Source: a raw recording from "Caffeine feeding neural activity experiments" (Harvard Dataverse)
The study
Five starved, tethered female Drosophila were imaged in 4-min trials before, during and after drinking sucrose alone (one fly) or sucrose with 8 mg/ml (one fly) or 40 mg/ml caffeine (three flies). Trials of one fly are repeated measures.

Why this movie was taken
An unfed baseline, starting 14 min before this fly's feeding trial; it has had no caffeine yet. Starved 21-23 h, on an air-supported ball. All neurons express GCaMP6f (calcium) and tdTomato (anatomy). Two-photon cross-section of the cervical connective (axons between brain and nerve cord), dorsal up (inferred); axons appear as ellipses, paired giant fibres at the dorsal midline. Top left: green GCaMP6f, magenta tdTomato, not motion-corrected. Top right: motion-corrected GCaMP dF/F; black 0 or less, blue 40%, red 100%, orange 200%, yellow 300%, white 400% or more; F0 from this trial's dim frames. Residual motion can mimic signal, mainly at edges. Bottom: synchronised side camera, head right; averaged, so moving legs or ball blur and steps are unresolved. 243 frames, 0.986 s each, 0-239.5 s; 0.48 µm/px across, about 0.5 vertically (inferred).

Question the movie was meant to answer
What calcium activity is there in the connective of a starved, unfed fly, where and when, and does it relate to the fly's behaviour?

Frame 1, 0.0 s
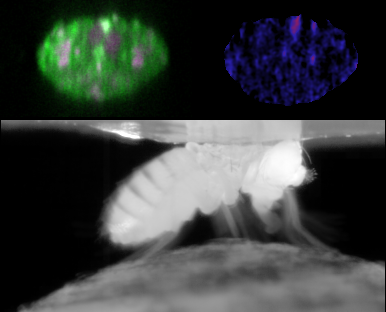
The cervical connective is the fly's neck cable: descending axons carry commands from the brain to motor circuits in the nerve cord, while ascending axons return information about limb movement and body state. Spikes admit calcium, which brightens GCaMP6f over tenths of a second and fades more slowly, so each one-second frame reports recent activity rather than single spikes. tdTomato does not sense calcium and marks where the axons lie. This trial asks which axons are active in a hungry, unfed fly, and whether they follow its behaviour, giving a baseline for the later caffeine feeding.

At the start, the fly is probably walking: the ball and the fore- and midlegs smear against a sharp thorax and abdomen, though single steps cannot be resolved. Its proboscis is also partly extended beneath the head. Most of the connective shows only weak, speckled dF/F that is largely indistinguishable from noise. The exception is a compact bundle at the dorsal midline, just above the giant fibres, where dF/F reaches about 50-65% and raw GCaMP is also brightest. Smaller, weaker spots lie to one side. The giant fibres, the large GCaMP-poor profiles, show no rise beyond that of the section around them, consistent with their known role in rapid escape. One frame cannot yet link the midline activity to movement.

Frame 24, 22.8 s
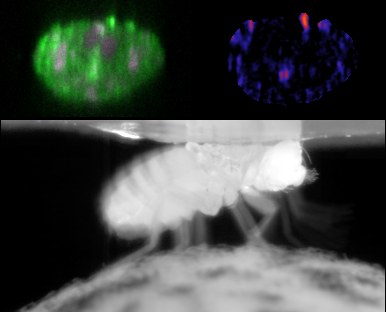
The fly walks, stops to sweep its forelegs for several seconds, then walks again briefly, and its connective activity follows. Ball and legs blur from 1 to 8 s, and a paired ventromedial spot rises to 80-100% by 4.0 s with dorsal and dorsolateral axons. At 8.9 s a different pattern appears: dorsal axons on both sides, including one beside the midline, flash to about 180-260% as the midlegs settle and the forelegs start wide sweeps, while the ventromedial pair fades. This may be a signal for switching from walking to foreleg movement, though these axons lie at the edge, where tissue motion can add signal.

By 12.9-19.8 s the ball is sharp, the mid- and hindlegs are planted, and the forelegs sweep before the head, in grooming or reaching. Calcium dwindles to a few scattered spots, so sweeping alone does not sustain broad activity here. At 20.8-22.8 s the ball, midlegs and abdomen move again, the ventromedial pair returns to about 75%, and the dorsal axon beside the midline exceeds 150%. Judged against the giant fibres, this axon is a neighbour of the bundle active at 0 s, which is now dim. The ventromedial pair probably carries a movement signal, descending or ascending; the dorsal axon may reflect posture or the start of movement. The giant fibres stay quiet.

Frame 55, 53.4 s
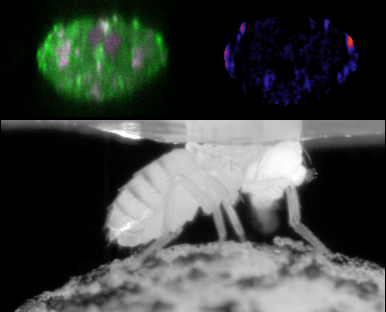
The fly walks in two long bouts separated by a short stop, and its axon groups separate at each halt. A brief movement at 27.7 s raises the ventromedial pair to about 55%. From 31.7 to 39.6 s ball and legs blur, the pair varies between about 15 and 95%, and dorsolateral axons on both sides climb to about 200%. At 40.6 s the legs are planted and the ball is sharp: the pair falls to near baseline within one frame, while the dorsolateral axons stay near 150-220% as a foreleg sweeps and the proboscis extends. Dorsal axons flash to about 175% one second later. Walking resumes from 42.6 s and the pair returns to 75-90%.

The fly stops again at 52.5 s. The pair is again silent, but one dorsolateral spot stays above 200%, still exceeding 100% at 53.4 s beside planted legs. The ventromedial pair therefore fits locomotor drive or ascending walking signals, as do most ascending neurons in other flies [PMC10076225]. The dorsolateral axons outlast both stops, so they are not simply a walking signal; they could mark the transition to standing, or accompany the proboscis, which extends without food at each of these halts. Edge signals remain vulnerable to tissue motion. The giant fibres stay quiet.

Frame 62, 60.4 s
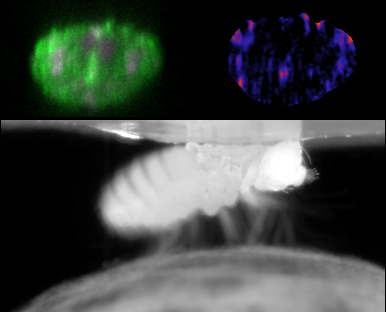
The fly goes from standing and moving its proboscis to foreleg sweeping, then to apparent walking, and the walking-linked axons re-engage. At 54.4-55.4 s the proboscis still blurs beneath the head, yet the strong dorsolateral spot fades to about 30% and then to baseline. Its activity thus ends within about three seconds of the stop and does not follow proboscis extension. A dorsal axon near the midline reaches about 85% at 55.4 s while the legs remain planted, so it is not simply a walking signal; it may carry posture or preparation.

At 57.4 s the forelegs sweep and the ball begins to move, with only a small ventromedial rise, though tissue motion could hide small axons. Mid- and hindlegs blur from 58.4 s; the ventromedial pair rises with them to about 80% by 60.4 s, as dorsolateral axons recruit on both sides. This repetition strengthens the pair's walking link, but one-second frames cannot separate descending command from ascending feedback. The giant fibres stay quiet.

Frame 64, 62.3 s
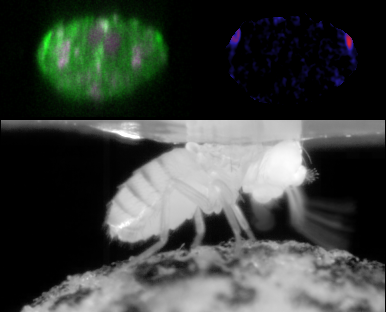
The fly stops walking within about a second and switches to foreleg sweeping, and its ventromedial axons fall silent with the change. By 61.4 s the ball is sharp and the mid- and hindlegs are planted. The ventromedial pair has already dimmed to about 50% and reaches baseline by 62.3 s, a decline quick enough to fit firing stopping and GCaMP6f signals decaying. This further stop strengthens its walking link.

Dorsolateral axons on both sides behave differently: they stay above 100% at 61.4 s as the pair fades, then remain alone at 62.3 s, at roughly 60-100%. This repeats the outlasting seen at 40.6 and 52.5 s. Raw GCaMP is also bright at both edges, so motion alone is a weaker explanation. A blurred process under the head is the proboscis extending again, as at 53.4 s. These axons may report the change from walking to standing, or the proboscis and foreleg movements that accompany it; one stop cannot tell these apart. The giant fibres remain quiet.

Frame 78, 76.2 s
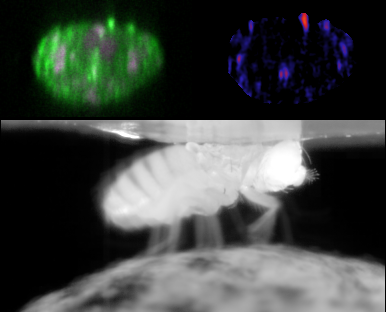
The fly alternates short bouts of apparent walking with pauses, and the ventromedial pair follows. It reaches only about 55% in the first frames of bouts at 64.3 and 69.3 s, which may straddle movement onset, but 70-75% at 70.3 and 76.2 s, and it is near baseline in the sharp-ball pauses at 67.3 and 74.2 s. It therefore tracks movement closely, within the one-second limit of the frames.

The pauses weaken the proboscis and foreleg explanations for the dorsolateral axons. They are bright at 71.3 s with no clear proboscis, stay bright for about two seconds, yet are nearly silent at 74.2 s while forelegs sweep and the proboscis blurs. Activity tied to the walk-to-stop transition, lasting one to three seconds, fits better; decay of the indicator alone should be quicker.

At 76.2 s a dorsal axon beside the midline exceeds 100% and is bright in raw GCaMP as the abdomen shifts, much as at 22.8 s. It was weaker in the earlier bouts, so it may report posture or a particular movement rather than walking itself. The giant fibres stay quiet.

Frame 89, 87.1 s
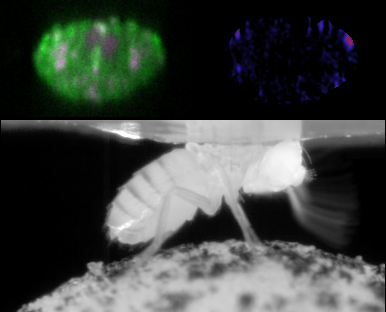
The fly goes from walking to wide foreleg sweeps in front of its head, and a group of dorsal axons fires in one burst as it stops. At 78.2 s legs and ball still blur and the ventromedial pair is near 80%. It dips to about 15% at 82.1 s, when the forelegs already sweep while the ball turns, recovers to about 70% at 84.1 s, and is near baseline at 85.1 s when the legs plant. It probably follows stepping rather than any ball movement.

Two dorsal patterns differ in timing. Dorsolateral axons on both sides strengthen from 80.2 s, reach about 95 and 155% at 84.1 s while the ball still moves, and then fade over about three seconds after the stop. Separately, dorsal axons on both sides of the midline jump to about 170-260% at 85.1 s, with raw GCaMP brightening too. The same burst came at 8.9 s, also as the midlegs settled and wide foreleg sweeps took over, so it may command or report that switch, though edge motion may contribute. By 87.1 s it has gone while the forelegs still sweep, so sweeping does not sustain it. The giant fibres stay quiet.

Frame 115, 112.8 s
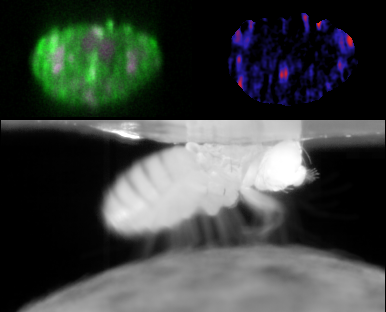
The fly alternates walking with three stops before a more vigorous bout, and its axons re-engage each time it walks. Legs and ball blur at 90-92 s and the ventromedial pair reaches about 85%. It is silent once the legs are planted from 94 s. At 96.0 s the proboscis is clearly extended, yet apart from one edge spot the connective is near baseline, so proboscis extension does not require strong dorsolateral activity. A short bout at 98-99 s brings the pair back to about 80%, and at 100.0 s the forelegs sweep with only modest dorsolateral edge activity.

Walking resumes by 101.9 s, with the pair at 50-80% until 108.9 s. At 109.9 s the fly stops for about a second, legs sharp and proboscis out: the pair drops to near baseline while one dorsolateral side stays near 190%. Walking then restarts and the pair exceeds 90% by 112.8 s, with the legs fully blurred and the abdomen lifted. The dorsolateral axons thus build up during walking and hold through a brief halt. The dorsal-midline bundle rises weakly at 110.8 s, as at 0 s also with the proboscis out; other dorsal axons rise at 91-92 and 112.8 s, perhaps with posture. The giant fibres stay quiet.

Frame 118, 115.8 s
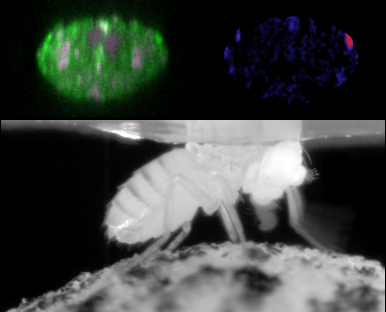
The fly stops its vigorous walk within a second, keeps sweeping a foreleg and then extends its proboscis without food; most connective activity falls away, leaving mainly one dorsolateral group. By 113.8 s the ball is sharp and the mid- and hindlegs are planted; the ventromedial pair has dropped to about 50% and reaches baseline by 114.8 s, another clear stop that supports its walking link. The dorsal axons fade too as the abdomen lowers.

Dorsolateral axons on both sides outlast the stop. One side stays near 150-170% through 114.8 s, with raw GCaMP bright there too, and is still about 100% at 115.8 s, while the other dwindles. Simple GCaMP6f decay should be quicker, so some firing probably continues. The proboscis appears at 114.8 s, after this activity began, so extension cannot have started it. Persistence for a few seconds after walking, seen at several earlier stops with or without the proboscis, is the simpler description. Edge motion remains possible. The giant fibres stay quiet.

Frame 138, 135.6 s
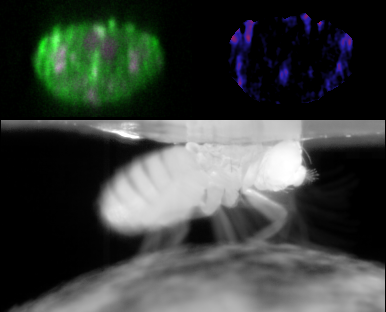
The fly alternates three walking bouts with standing and foreleg sweeping, and the connective switches with it between broad activation and near silence. As legs and ball blur at 118.8 s, the ventromedial pair returns to about 80% and dorsolateral axons rise on both sides. At 120.7 s the ball still turns under sweeping forelegs, but the pair is already silent, so ball movement alone does not drive it. By 122.7 s the ball is sharp, the mid- and hindlegs are planted, and nearly everything is at baseline despite wide foreleg sweeps. A bout of about a second at 124.7 s brings the pair back to about 85%, and it falls again as the ball slows at 125.7 s.

From 126.7 to 129.6 s the fly stands and extends its proboscis, yet the dorsolateral group active at 115.8 s stays near baseline, so extension does not sustain it.

Walking resumes by 131.6-132.6 s with the pair near 70-80%. At 135.6 s the fly still walks with its abdomen raised, but the pair has weakened to about 50% while dorsal and dorsolateral axons remain at 60-70%, so the groups are probably controlled partly separately. The connective also shifts, which could inflate the edge signal. The giant fibres stay quiet.

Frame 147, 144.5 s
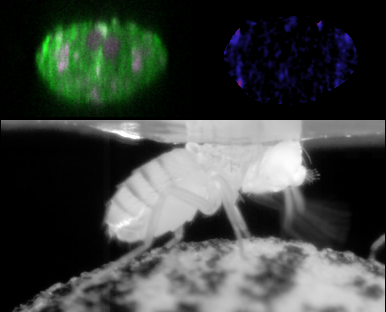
The fly stops walking, makes two brief new bouts, and stops again, and its connective switches off and on with it. Walking is already slackening at 136.6 s. By 138.6 s the mid- and hindlegs are planted and most axons have fallen to baseline, though the forelegs still sweep. At 140.5 s the abdomen shifts and the ball starts to move, yet dF/F is little more than noise with a faint dorsal spot, so abdominal movement alone does not strongly drive the dorsal axons.

One second later, with legs and ball blurred, both ventromedial spots reach about 70%, with dorsal and dorsolateral axons also rising. They fade to baseline by 142.5 s as the ball slows, a rapid rise and fall suggesting a short spike burst tied to stepping. At 143.5 s legs and ball blur again and the pair returns, though only to about 45%; the raw connective is also smeared, so tissue motion may hide part of it. At 144.5 s the forelegs sweep, the pair fades again and weak dorsolateral edge signal remains, possibly from tissue motion. The giant fibres stay quiet.

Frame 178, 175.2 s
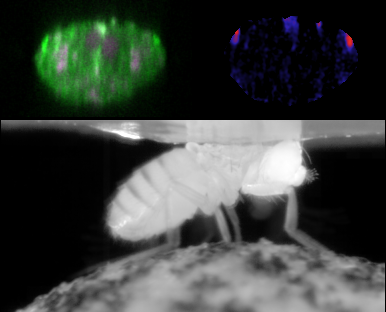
The fly stands, starts a long walk with a dorsal burst, then stops and walks twice more, and its axon groups separate clearly. At 148.5 s, with mid- and hindlegs still planted and the ball sharp, dorsal axons on both sides of the midline jump to about 180-270% while the rest of the connective is near baseline. Walking follows at 149.4 s, so this burst precedes it. Similar bursts at 8.9 and 85.1 s came as walking gave way to foreleg sweeping, so it probably marks a switch of action or the sweep itself. A fibre stuck to the ball also reaches the forelegs here, so touch is another possible cause.

The ventromedial spots rise to about 75% by 150.4 s and again at 170.2 s during walking. They are near baseline at 160.3, 165.3 and 175.2 s, when the legs are planted, again fitting stepping.

The dorsolateral axons build to about 160-170% during the long walk and outlast each stop. One side stays near 100% at 160.3 s with the proboscis out and fades within two seconds; both exceed 100% at 165.3 s during foreleg sweeping and fade by 168.2 s. One again exceeds 100% at 175.2 s, with raw GCaMP bright. Since neither proboscis nor forelegs account for them, a signal lasting a few seconds after walking is likelier. The dorsal-midline bundle rises weakly at 175.2 s. The giant fibres stay quiet.

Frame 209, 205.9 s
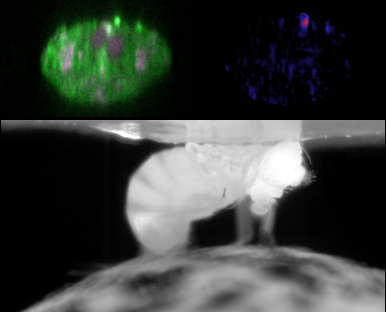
The fly enters a new, sustained posture: within a second of the stop at 175.2 s it curls its abdomen strongly downward, with the tip at or near the ball, and holds the bend through 205.9 s while the hindlegs trail behind and the ball keeps turning. The curl resembles egg-laying or substrate probing, but no egg is visible; bracing or pushing against the ball is equally possible.

The walking-linked pattern persists at first: the ventromedial spots stay at about 50-70% until 182.1 s and dorsolateral axons remain active. From 184.1 s the ventromedial spots are mostly silent although ball and legs still blur, so ball movement in this posture does not need them; the fly is probably struggling or pushing rather than stepping normally. The dorsolateral axons reach baseline by 185.1 s.

One dorsal axon beside the midline, with a weaker lateral neighbour, is then the main activity, but intermittently: it rises at 185.1 s, is near baseline from 187 to 194 s, and reaches about 100% at 196-203 and 205.9 s, with raw GCaMP brightening. The bend is held throughout, so the axon does not simply report it; it may carry a command or feedback from intermittent effort. The bend also shifts the connective, which could affect this edge. At 205.9 s the proboscis is clearly extended without reviving the dorsolateral axons. The giant fibres stay quiet.

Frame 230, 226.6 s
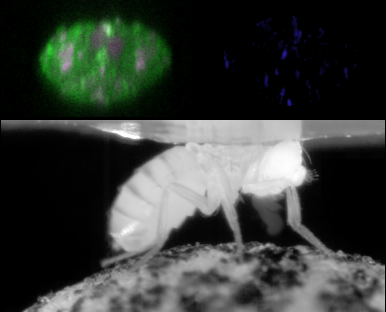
The fly keeps struggling or walking with its abdomen bent, then plants its legs and relaxes the bend, and its connective falls silent in two steps. While legs and ball blur, two patterns alternate. At 208.8-209.8, 215.7 and 219.7 s the ventromedial spots return to about 65-80%, with dorsolateral margins rising at most of these times, above 200% on one side by 219.7-220.7 s. At 211.8-213.8 s, with the proboscis extended and the ball still blurred, both are weak and mainly the dorsal-midline bundle is active, so ventromedial activity does not simply scale with ball movement. Rim-like signal on both sides probably includes tissue motion.

At 221.7 s the legs are planted, the ball is sharp and the ventromedial spots are silent, yet both dorsolateral groups still exceed 160%, the clearest example of their outlasting walking. They halve or more each second and reach baseline by 223.7 s, when almost everything is quiet, and it stays so at 226.6 s. Persistent firing, then indicator decay, would explain this; the sharp, still body makes motion a weaker cause. The dorsal axons quieten as the curl relaxes, but walking stops too, so the causes cannot be separated. The process beneath the head is the proboscis, extended without food while the legs stay planted. The giant fibres stay quiet.

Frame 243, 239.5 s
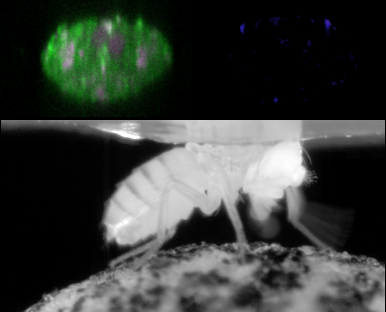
The fly stands still for about nine seconds while extending its proboscis without food, then sweeps its forelegs, and only that change of action brings a brief, modest dorsal rise. From 226.6 to 235.5 s the legs stay planted and dF/F is limited to weak, fixed spots. By 235.5 s the process beneath the head is bright and continuous with the mouthparts, confirming the proboscis. Extension thus again occurs without strong dorsolateral activity.

At 236.5 s, as one foreleg begins to move and before the abdomen changes, a dorsal axon beside the midline rises to about 80%. At 237.5 s both forelegs sweep and the abdomen straightens; a few dorsal and dorsolateral spots reach only about 25-55%, perhaps a transition or postural signal, though edge motion may contribute. By 239.5 s only weak spots remain while sweeping continues, so the rise follows its onset rather than its upkeep. The ventromedial axons and giant fibres stay quiet. Over this unfed trial, the ventromedial axons follow stepping most consistently, dorsolateral axons often outlast it by a few seconds, and the dorsal groups remain less specific.

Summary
The cervical connective carries descending commands and ascending body signals, and in this unfed fly its activity changes with behaviour within about one frame. The fly alternates apparent walking with standing, foreleg sweeping and foodless proboscis extension. A ventromedial pair rises to about 50-100% in almost every walking bout (for example 4.0, 34.6, 60.4, 92.0, 112.8, 124.7, 150.4, 170.2 s), together with a ventrolateral spot on one side, and falls to near baseline within about a second of each stop (40.6, 52.5, 62.3, 109.9, 160.3, 221.7 s). It is mostly silent while the abdomen is curled and the ball still turns (184-206 s). Dorsolateral axons build during walking and often outlast it by one to three seconds. Dorsal axons on both sides flash together at 8.9, 85.1 and 148.5 s, around switches of action; one beside the midline is intermittently active during the curl (176-220 s). Near silence returns when the fly stands (223.7-235.5 s). The giant fibres show no clear rise, although their dim GCaMP limits detection.

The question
Largely answered for when and where, not for why. Baseline activity is sparse and intermittent: ventromedial, ventrolateral, dorsolateral and dorsal axons are active while most of the connective stays near baseline. It does relate to behaviour. The ventromedial pair follows stepping best and does not rise with foreleg sweeping, unlike the medial-ventral descending pair linked to head grooming in other flies [PMC9605690]. Dorsolateral axons stay active with the legs planted after walking (40.6, 71.3, 165.3, 221.7 s), yet are quiet in similar sweeping at 122.7 and 239.5 s and during proboscis extension at 128.7 and 235.5 s, so neither act explains them. In another starved, unfed fly of the set, standing with proboscis extension likewise left the connective nearly silent, and movement recruited the dorsolateral edges. One-second frames cannot separate command from feedback, the side view does not resolve steps, and edge signals include some motion. This is one trial of one fly, and it cannot show whether hunger causes the activity.

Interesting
First, dorsolateral axons outlast walking by one to three seconds (40.6, 52.5, 71.3, 114.8, 165.3, 221.7 s). They could carry a stopping signal or a short-lived memory of walking; rest-encoding descending axons do lie at the lateral extremities in other flies [PMC9605690]. Confidence is moderate that it is neural, because GCaMP at these edges rises three- to fourfold while tdTomato rises less than twofold, but low on function. Image sparse driver lines with faster behavioural video.

Second, dorsal axons on both sides burst for about a second when walking gives way to wide foreleg sweeps (8.9, 85.1 s) and just before walking starts (148.5 s). They could signal a change of action or a touch to the forelegs. Confidence is moderate that the burst is neural, low on cause, with three events. Touch the forelegs of a standing fly and compare with spontaneous switches.

Third, the ventromedial pair falls silent while the curled fly still turns the ball. It might encode normal stepping rather than leg or ball movement. Confidence is moderate that it dissociates, low on why, since bending shifts the connective. Regress its signal on ball rotation and leg kinematics across flies.

